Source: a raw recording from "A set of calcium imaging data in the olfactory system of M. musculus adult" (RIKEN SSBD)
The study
In vivo two-photon GCaMP imaging (variant not recorded) of the adult mouse olfactory system, from sensory neurons to mitral/tufted cells. The experiments compare activity during nasal airflow (natural breathing, artificial sniffing or continuous flow) and during odors at several dilutions.

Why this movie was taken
It is one recording of a set; a companion uses periodic airflow, one artificial sniff per 0.6 s. Here airflow is continuous (inferred from the label 'Con'), with amyl acetate 1:1000 (inferred from 'Aa1000'); the odor may be pulsed. The tissue is olfactory bulb, mitral/tufted cells, inferred to be dendrites in glomeruli. Both panels show the same 509 x 24 µm strip, 0.66 µm per pixel. Top: gray fluorescence, fixed contrast, lightly smoothed. Bottom: dF/F against the mean of 41-46 s, 4 µm blur: black no change, red +30%, yellow +80%, white +150% or more, blue -25%, cyan -50%. Frames are 0.106 s apart, each the mean of 3 scans, covering 41.0-60.8 s of 315 s. Odor onset near 48 s, the first of six presentations, is inferred, not recorded. No motion, bleaching or detector-offset correction; no breathing trace.

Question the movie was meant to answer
Does mitral/tufted calcium change around odor presentation under continuous airflow, and if so where and when?

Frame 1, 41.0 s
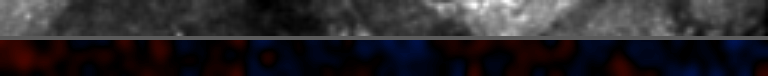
Mitral and tufted cells, the output neurons of the olfactory bulb, are at rest or only weakly active here, before the inferred odor onset. Each usually sends one apical dendrite into a single glomerulus, where its tuft receives glutamate from the axons of sensory neurons that share one odorant receptor. Depolarization lets calcium in, and GCaMP reports that rise. Periglomerular and short-axon cells restrain the tufts, so an odor can excite one glomerulus while suppressing its neighbor.

The strip is long enough to cross several glomeruli. The brighter, finely textured patches are probably dense dendritic tufts, and the dark gaps between them probably sparsely labelled borders or vessels. Resting brightness reflects GCaMP amount and focus as well as calcium, so the brightest patch need not be the most active.

Normally each inhalation delivers odor and rhythmically drives the bulb. Airflow itself can also excite sensory neurons, which in other work respond to mechanical stimuli. Steady flow should remove much of that rhythm and test what amyl acetate evokes without sniff-timed input.

For now dF/F shows only faint, patchy deviations of both signs, with slight elevation at one end. These are probably scan noise and small spontaneous fluctuations; no glomerulus-sized patch stands out as strongly active.

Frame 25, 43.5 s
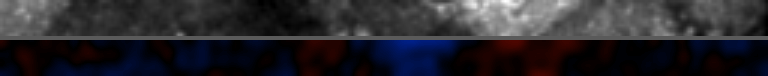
The mitral and tufted cells remain at baseline, with no sustained response before the inferred odor onset. One dim patch beside the brightest tuft does waver as a unit: over about 45-50 µm, close to the width of a small glomerulus, its dF/F swings to about 5-8% above the mean at 42.1-42.4 s and falls to about 9% below it near 43.3 s, still 6% below at 43.5 s, having also dipped slightly earlier. The neighboring bright tuft does the opposite meanwhile, reaching about 8% above its mean at 43.2 s, so the strip is not rising and falling together.

Scan noise alone would not be expected to span such a patch, so part of the flicker I put down to noise may be real. Tufts within one glomerulus share sensory input and are coupled by gap junctions and glutamate spillover, so their spontaneous calcium could fluctuate together, perhaps driven by the steady airflow. Small breathing or pulse movements of the tissue could do the same. Any odor response must exceed and outlast these swings.

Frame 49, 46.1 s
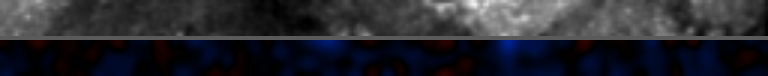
The mitral and tufted cells are still at baseline, and no glomerulus-sized tuft group has begun a sustained rise. The largest swing so far is in the brightest tuft, which sinks to about 12% below its mean at 45.6 s and is back near it by 45.8 s, so a brief dip of that size does not need odor-evoked inhibition. The dim patch beside it rises to about 7% above its mean at 43.8 s and 5% at 45.2 s, dips by about 5% at 45.7 s and is near zero by 46.1 s, so its earlier fall was not lasting inhibition.

The tuft at the far end flips between about 4-5% above and below its mean within about 0.4 s, more than once. GCaMP usually decays over a few tenths of a second or longer, so repeated reversals this fast fit noise or small movements in depth at least as well as bursts of spiking. At 45.6-45.7 s the far tuft, dim patch and bright tuft all dip together, which could mean common synaptic input or breathing movement. Most of the time, however, the tufts are only weakly correlated, so a single shared cause does not explain the flicker.

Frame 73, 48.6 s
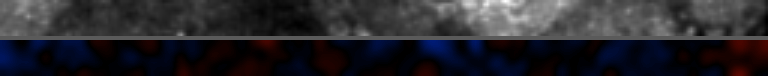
The mitral and tufted cells still show no convincing odor response, about half a second after the inferred onset near 48 s. The dim patch beside the brightest tuft falls about 6% at 47.3-47.4 s, returns to its mean by 47.8 s, dips by about 8% at 48.2 s and recovers by 48.6 s. Lateral inhibition could produce a brief dip, but this patch also dipped well before the odor was due. The small tuft at the end nearest the brightest one is only about 2-3% up at 48.6 s, a little more at its outer edge; it rose by about 4% at 46.3-46.6 s and faded, so this is still within its noise.

The tuft at the opposite end rises about 4-5% at 47.3-47.5 s as the dim patch falls, then dips as that patch recovers. A uniform shared drive does not explain this; tissue movement could, because it can brighten one region while dimming another.

Steady flow removes the wait for an inhalation, but odor must still travel to the nose, cross the mucus and activate receptor signaling. A short delay is therefore plausible, and the true onset may be later than inferred.

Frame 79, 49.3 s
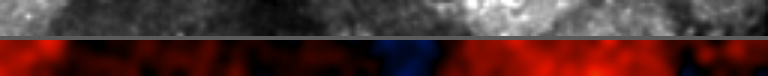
The mitral and tufted cells now show their first likely odor response, and several glomeruli join almost at once. Until 49.2 s their tufts only flicker; by 49.3 s, a single frame later, the brightest tuft, the tuft next to it and the one at the far end have risen about 20%, at least five times the standard deviation of their earlier flicker. Probably amyl acetate has reached the sensory neurons, whose glutamate depolarizes the tufts and opens calcium channels. At 1:1000 the odor may recruit several receptor types, which would explain the shared onset.

The dim patch beside the brightest tuft instead sits about 3% below its mean, recovering from about 5% below at 49.2 s. That is no larger than its earlier dips, so it is not evidence of lateral inhibition. The small end tuft that I flagged rises only modestly and patchily.

The tissue texture stays in place and the dimmest stretches change least, which argues against a large shift or added light. Persistence will be the test.

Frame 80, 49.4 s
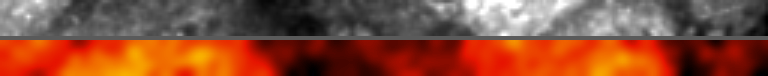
The odor response becomes strong and glomerulus-specific, as a dim tuft region beside the far-end tuft goes from about 6% to about 50% above its mean in one 0.1 s frame, and to more than 60% in places. So large a calcium rise suggests that many of its mitral and tufted cells depolarized nearly together, probably with bursts of spikes. The region spans about 130 µm and stops at the dark gap, which fits one large glomerulus or two adjacent ones. Its steep rise comes about a frame after its neighbors' but overtakes them, perhaps because its receptor neurons reach threshold later or because local inhibition briefly holds it back.

The brightest tuft and the one next to it climb further, to about 40-45%, while the stretch between the two active zones and the small end tuft rise only slightly. The dim patch beside the brightest tuft is now about 15% above its mean. My argument that the dimmest stretches change least no longer holds generally: low resting fluorescence does not mean unresponsive.

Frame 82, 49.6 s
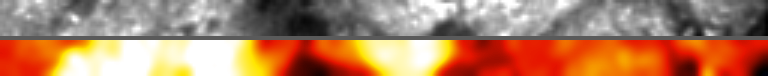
The mitral and tufted cells of a further glomerulus now join. In the stretch bordering the brightest tuft, a zone about 65 µm wide, apparently including the dim patch I have followed, climbs from roughly 15% above its mean to about 65% at 49.5 s and 125% or more by 49.6 s. That stretch was therefore late, not weakly responsive.

Much of the large region beside the far-end tuft jumps past 150% by 49.5 s and then changes little. The first responders peak instead: the far-end tuft, the brightest tuft and the latter's neighbor ease from about 40-60% at 49.5 s to 30-50%. Early onset thus does not predict the largest response.

The late, steep rises probably reflect synchronized bursting; in bulb slices, repeated spiking of external tufted cells excites mitral cells supralinearly through glutamate spillover [PMC6709216]. Weaker receptor drive or periglomerular inhibition could cap the others. The small end tuft joins late too, nearly doubling in this frame to about 40%, patchily, and part of the gap beside the large region stays near baseline, against a field-wide brightening.

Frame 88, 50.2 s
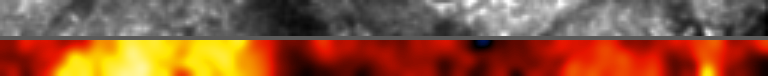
The responding glomeruli now fall out of step: some fire twice, one fires and switches off, and one stays on. The first responders (far-end tuft, brightest tuft and its neighbor) sag by 49.8 s and peak again at 50.0 s, about 0.5 s after their first peak. The large region falls from its saturating peak to about 50-55% by 50.0 s, then climbs again to about 80% by 50.2 s, higher in places, trailing them as it did at onset.

The late glomerulus beside the brightest tuft peaks near 49.7 s, around 140% or more, and drops to about 20% by 50.2 s. Its mitral and tufted cells probably stopped bursting, through periglomerular inhibition or loss of receptor drive, letting calcium clear; it may yet rejoin.

The small end tuft also peaks at 49.7 s, near 45%, but gives up only a third of that and holds about 30-35%. A spot about 10 µm wide within it holds near 80%, perhaps a single dendrite or cell body.

No rhythm of this period was visible before the odor, so the steady flow alone does not impose it. Residual breathing, the odor pulse or bulbar circuits could generate two cycles; one repeat cannot decide.

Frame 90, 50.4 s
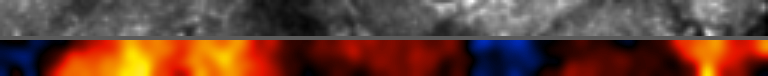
The mitral and tufted cells of the first-responding glomeruli shut down together, and two tufts slip below their pre-odor level. The brightest tuft drops from about 14% above its mean at 50.2 s to about 6% below, more in its core; the far-end tuft goes from about +20% to just below zero, and the brightest tuft's neighbor from about 35% to under 10%. This fall follows their second peak without a pause. Receptor drive may be fading and periglomerular inhibition may be adding to it. Undershoots this shallow are still within the range of the pre-odor swings, so they are not yet evidence of suppression.

The large region again lags, easing from about 80% to 50-55%. The late glomerulus stays near 15-20% and does not rejoin.

The small end tuft does the opposite: its cells climb slightly again to about 40%, more around the persistent spot. Its input or local inhibition probably differs, and its steadiness argues against field-wide dimming.

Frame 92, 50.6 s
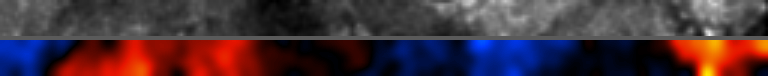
The mitral and tufted cells of several glomeruli are now sinking below rest rather than starting another cycle. The first responders peaked near 49.5 and 50.0 s, so a rhythm of that period should have lifted them again by about 50.5-50.6 s. Instead the brightest and far-end tufts sink steadily to about 12-14% below their means, past the pre-odor swings of the far-end tuft and slightly past the deepest one of the brightest. That weakens any simple steady rhythm.

The suppression also widens: the late glomerulus goes from about +15% to about 6% below its mean, a little more on the side nearest the brightest tuft, and that tuft's other neighbor settles near zero. Resting calcium sustained by ongoing spiking is probably falling. Periglomerular and granule cell inhibition could cut it, but so could reduced glutamate input: in other imaging, suppression of mitral/tufted calcium nearly always came with suppressed glutamate onto their dendrites [PMC8059884]. Slow tissue movement remains possible.

The large region fades to about 20%, as expected if its bursting has stopped and calcium is clearing. The small end tuft barely changes, so its cells are probably still driven, or clear calcium slowly.

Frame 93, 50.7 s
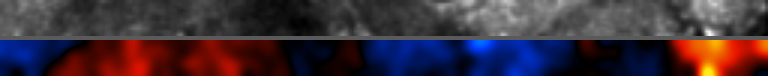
The mitral and tufted cells outside the small end tuft keep shutting down, and suppression spreads to later responders rather than deepening in the first ones. The large region falls from about 21% to 13% above its mean in one frame. Its decline since 50.2 s, with no new rise, fits calcium clearing after bursting stopped. The late glomerulus is now about 10% below its mean across its width, and parts of the brightest tuft's other neighbor begin to dip, while the brightest and far-end tufts level off at about -10 to -13%.

This lag suggests each glomerulus goes through excitation, then suppression, on its own schedule. Local inhibition could set that schedule, or receptor drive may fall below its resting level at different times in different glomeruli. The odor pulse may also have ended.

The small end tuft still holds at about 40%, with more at its persistent spot, so a uniform loss of signal does not explain the suppression.

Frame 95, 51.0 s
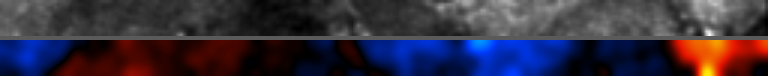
The mitral and tufted cells settle into a divided state: several tufts stay suppressed while the small end tuft remains active. The large region declines from about 13% to 7% above its mean. Since 50.2 s its signal has roughly halved every 0.2 s, as expected if bursting stopped and calcium and GCaMP are relaxing passively.

The small end tuft barely changes, at about 35-40% overall, over an interval in which the large region loses about half its signal. Slow calcium clearing, which I offered earlier, is therefore less likely than continued spiking or receptor input, and the odor may still be present. A focus shift remains possible, but the tissue texture of the neighboring tufts holds steady.

Suppression deepens to nearly 20% in the brightest tuft, more in one spot, and holds at about 12% in the far-end tuft and the late glomerulus. The brightest tuft's other neighbor dips only a few percent. A dip lasting this long suggests sustained inhibition, or lost resting drive, rather than a brief breathing movement.

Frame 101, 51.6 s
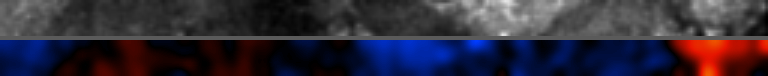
The mitral and tufted cells of the brightest tuft begin to escape suppression, while the small end tuft finally winds down. The brightest tuft rises from nearly 20% below its mean at 51.1 s to about 6% below, partly by 51.3 s and again in the last frame, though one spot stays low. The far-end tuft eases less, from about -14% to -8%. Resting spiking probably resumes as inhibition wanes or receptor drive returns, but the last step alone could be flicker or movement.

The late glomerulus stays near -14%, and shallow suppression of about 6% now covers most of the brightest tuft's other neighbor. Tufts suppressed first may thus recover first, fitting glomerulus-specific schedules.

The small end tuft fades from about 40% at 51.2 s to about 25%, with its spot still higher. It halves in roughly half a second, more slowly than the large region did. Its drive is probably weakening; the sustained activity I favored was not a stable plateau, and slow calcium clearance again contributes plausibly. The large region lingers near 3-5%, without a new burst.

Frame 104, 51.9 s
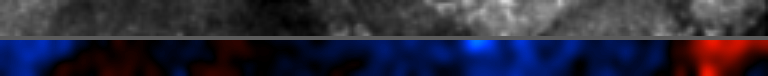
The mitral and tufted cells of the late glomerulus now come partly out of suppression, while those of the brightest tuft slip back into it. The late glomerulus stays near -14% through 51.7 s, then recovers to about -7% by 51.9 s, roughly 1.2 s after its suppression became widespread; resting spiking probably returns as inhibition wanes or receptor drive recovers. The brightest tuft, about 6% below its mean at 51.6 s, sinks to about 13% below, and the far-end tuft, briefly near -7%, returns to about -12%.

That contradicts my idea that tufts suppressed first recover first: the brightest tuft's escape did not last. Resting drive or inhibition may be fluctuating locally, but these opposite changes are small, and slight tissue movement could also produce them.

The large region is within about 1% of its mean, so its calcium has returned to baseline without an obvious undershoot. The small end tuft eases to about 17%, still the only tuft clearly active.

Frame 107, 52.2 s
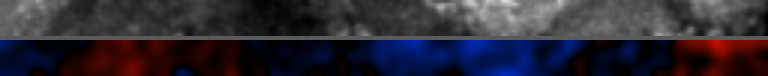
The mitral and tufted cells of the far-end tuft and the large region beside it may be getting a little renewed drive. Both hold through 52.1 s, then rise in one frame: the far-end tuft from about 11% below its mean to 3% below, the large region from zero to about 5% above, small but clear of its very quiet baseline. Returning receptor input or waning inhibition could lift both. However, the small end tuft drops in that same frame, from about 15% to 9%, and opposite steps at the two ends also fit slight tissue movement, as before the odor. Whether the rise lasts will decide.

The late glomerulus holds at about 8-9% below its mean, so its partial recovery from -14% has lasted but has not continued. The brightest tuft remains suppressed at about 9-15% below, while its other neighbor drifts toward its mean. Inhibition, or lost resting drive, therefore probably persists in the middle of the strip.

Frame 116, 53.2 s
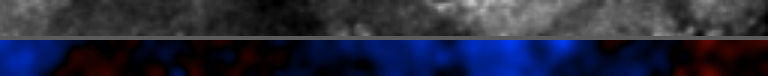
The mitral and tufted cells of the large region get only a weak, brief lift, which decouples from the far-end tuft. The region holds about 5-7% above its mean until nearly 52.6 s, then fades to near zero by 53.0 s. Lasting about half a second, it could be a small bout of spiking, but it is far below the first response. The far-end tuft instead drops to about -12% at 52.6 s, recovers to near -2% at 52.8 s and is back at -12% by 53.1-53.2 s, so its escape at 52.2 s was flicker, and shared returning drive is unlikely. Breathing movement or weak rhythmic input could cause such swings.

The brightest tuft stays at about -10 to -14% and the late glomerulus near -9%, over two seconds after suppression began. That suggests prolonged inhibition or lost resting drive, though uncorrected focus drift or bleaching could contribute. The small end tuft subsides to about 3-6%; its cells are nearly back to rest.

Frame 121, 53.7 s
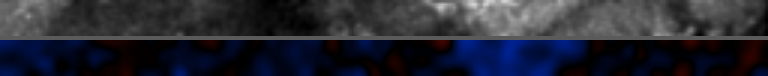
The mitral and tufted cells are converging on their resting level from both sides, as if the odor's excitation and the suppression that followed it were wearing off together. The late glomerulus climbs from about -10% at 53.3 s to its mean by 53.7 s, in steps over several frames. The far-end tuft rises from about -12% to -5%, mostly after 53.5 s. Meanwhile, the small end tuft loses its remaining few percent of elevation. Resting spiking is probably returning as inhibition wanes or receptor drive recovers, about 3 s after suppression became widespread, but these tufts have shown false escapes before.

Bleaching, which I raised earlier, should not reverse like this, so it is unlikely to explain the dimming there; a reversible focus shift still could. The brightest tuft eases from about -14% to -9% and is now the most suppressed tuft. The large region hovers near or just below zero, without a new burst.

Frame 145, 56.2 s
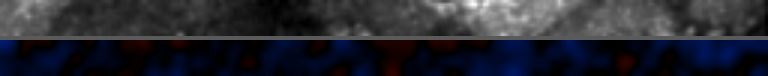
The mitral and tufted cells return unevenly toward rest, with no new odor-like burst. The brightest tuft first sinks again, to nearly 20% below its mean at 53.9 s, as deep as just after the odor response. It stays about 12-16% down until 54.5 s, eases to about -4% at 55.0 s, relapses to about -13% at 55.2-55.3 s, and is back near -3 to -5% by 55.8-56.2 s. Its suppression has thus lasted about five seconds, although its depth varies.

The far-end tuft shares only some of these swings. It falls to about -12% at 54.5 s, is slightly above its mean at 54.7 s, and then drifts back to about -5 to -8%. A shared influence, such as breathing movement or common input from the airflow, may add to both but does not dominate.

The late glomerulus follows its own course: after reaching its mean near 54.7 s it sinks to about -7% at 55.1 s and -10% at 55.7 s, and is close to its mean again by 56.2 s. Its recovery at 53.7 s was thus another false escape.

The large region stays within its pre-odor flicker. The small end tuft is now about 5% below its mean, so its prolonged excitation has ended.

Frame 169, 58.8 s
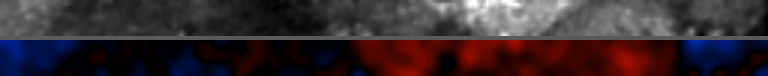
The mitral and tufted cells in the middle of the strip now overshoot their resting level, so the return toward rest I described was not an endpoint. The brightest tuft's other neighbor climbs gradually from about 57.3 s to about +12% by 58.4 s, and the late glomerulus fluctuates up to about +10%. The brightest tuft, still about 5% below its mean at 57.1 s, hovers around it for a second and joins them near +10% only by 58.6-58.8 s.

This rise takes over a second, unlike the one-frame odor onset, and it omits the large region, the strongest odor responder. A second odor volley is therefore unlikely. Rebound spiking as inhibition lifts, or rising spontaneous drive, is more plausible.

The elevation stops at the dark border of the small end tuft, which stays near -5%, and the far-end tuft remains below its mean. Those borders favor glomerulus-specific activity, but opposite signs at the ends also fit slow focus drift or tilt.

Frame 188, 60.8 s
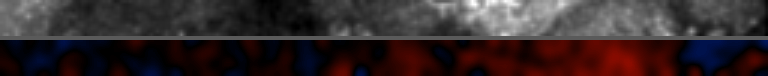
The mitral and tufted cells in the middle of the strip stop behaving as one elevated group, and each glomerulus follows its own course. The late glomerulus rises to about +18% at 59.4 s, then falls to about +5% by 59.8 s and near zero by 60.0 s, with one smaller rise at 60.4 s. The brightest tuft drops from about +10% to its mean at 59.9-60.1 s and recovers to about +5%. Its other neighbor instead builds to about +20% at 60.5 s and eases to about +12% by 60.8 s. Such staggered timing weakens the slow focus tilt I raised and favors local spontaneous or rebound spiking, though movement may add to it.

The large region stays near its mean, so nothing suggests a second odor volley. The far-end and small end tufts end within a few percent of their means.

This single presentation thus shows a fast, glomerulus-specific excitation from 49.3 s, then prolonged suppression in several tufts and uneven recovery; the later repeats must show which parts are reliably odor-evoked.

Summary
Mitral and tufted cells carry the olfactory bulb's output. In glomeruli, sensory axons excite their dendritic tufts, while local interneurons restrain them. From 41.0 to 49.2 s the tufts only flickered, by at most about 12%. At 49.3 s the far-end tuft, the brightest tuft and its neighbor rose together. The large region rose steeply at 49.4 s, and the late glomerulus beside the brightest tuft at 49.5 s; these two reached about +140% or more by 49.5-49.7 s. The first responders and the large region dipped and rose again near 50.0-50.2 s, while the late glomerulus shut off. By 50.6-51.0 s several tufts fell 10-20% below rest, through local inhibition or lost resting drive. The small end tuft instead stayed near +40% until 51.2 s, fading to near rest by about 53-54 s. Suppression waned unevenly, lasting about five seconds in the brightest tuft. From about 57.3 s the middle glomeruli rose slowly to +10-20%, probably through spontaneous or rebound activity, while the large region stayed near baseline.

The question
Mostly yes for this presentation. Mitral/tufted calcium clearly changes near the inferred odor onset: the rise at 49.3-49.6 s far exceeds eight seconds of earlier flicker, spreads between glomeruli in sequence and reaches most of the strip. Frames at 50.6-51.2 s show suppression in the brightest, far-end and late glomeruli beside continued excitation in the small end tuft; by 52.2 s that excitation is fading.

The companion with periodic airflow covers the same glomeruli and supports this. Its tufts pulse every 0.6 s before the odor, by up to about 25% in the brightest tuft's neighbor; no such rhythm appears here, so the continuous label fits. Its response has nearly the same start and order, the same suppressed tufts and the same prolonged small end tuft, but not the late elevation. Attribution to amyl acetate is therefore probable, though odor and airflow were not recorded. The roughly 1.3 s delay from 48 s could reflect delivery or an inaccurate onset. The suppression is shallow and focus was uncorrected; the late elevation is probably not odor-evoked.

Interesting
1. Glomeruli joined within about 0.3 s, and two later ones responded most. In the companion, the first responders pulse with airflow, while the large region and late glomerulus barely do. Tufts already coupled to airflow may thus reach threshold sooner; receptor affinity or recruitment of external tufted cells could also set the order. I am fairly sure of the order, to within a 0.1 s frame, but not of its cause. Compare order across the six presentations and dilutions, and image sensory axon terminals.

2. Several tufts peaked twice, about 0.5 s apart, then stopped, despite a flow that imposed no visible rhythm before the odor. Residual breathing, pulsed delivery or a bulbar rhythm triggered by the odor could pace them. Confidence is low with two cycles. Record nasal pressure and breathing, and align repeats.

3. The small end tuft responded late and for about two seconds while others were suppressed. Prolonged receptor drive or weaker inhibition could explain this. In other work glutamate onto mitral/tufted dendrites varies in onset and duration, and calcium suppression nearly always comes with reduced glutamate rather than needing lateral inhibition [PMC8059884]. The excitation is convincing and recurs in the companion; the mechanism is uncertain. Image its input with glutamate and GABA sensors, silence periglomerular or granule cells, and add a structural marker to exclude focus shift.

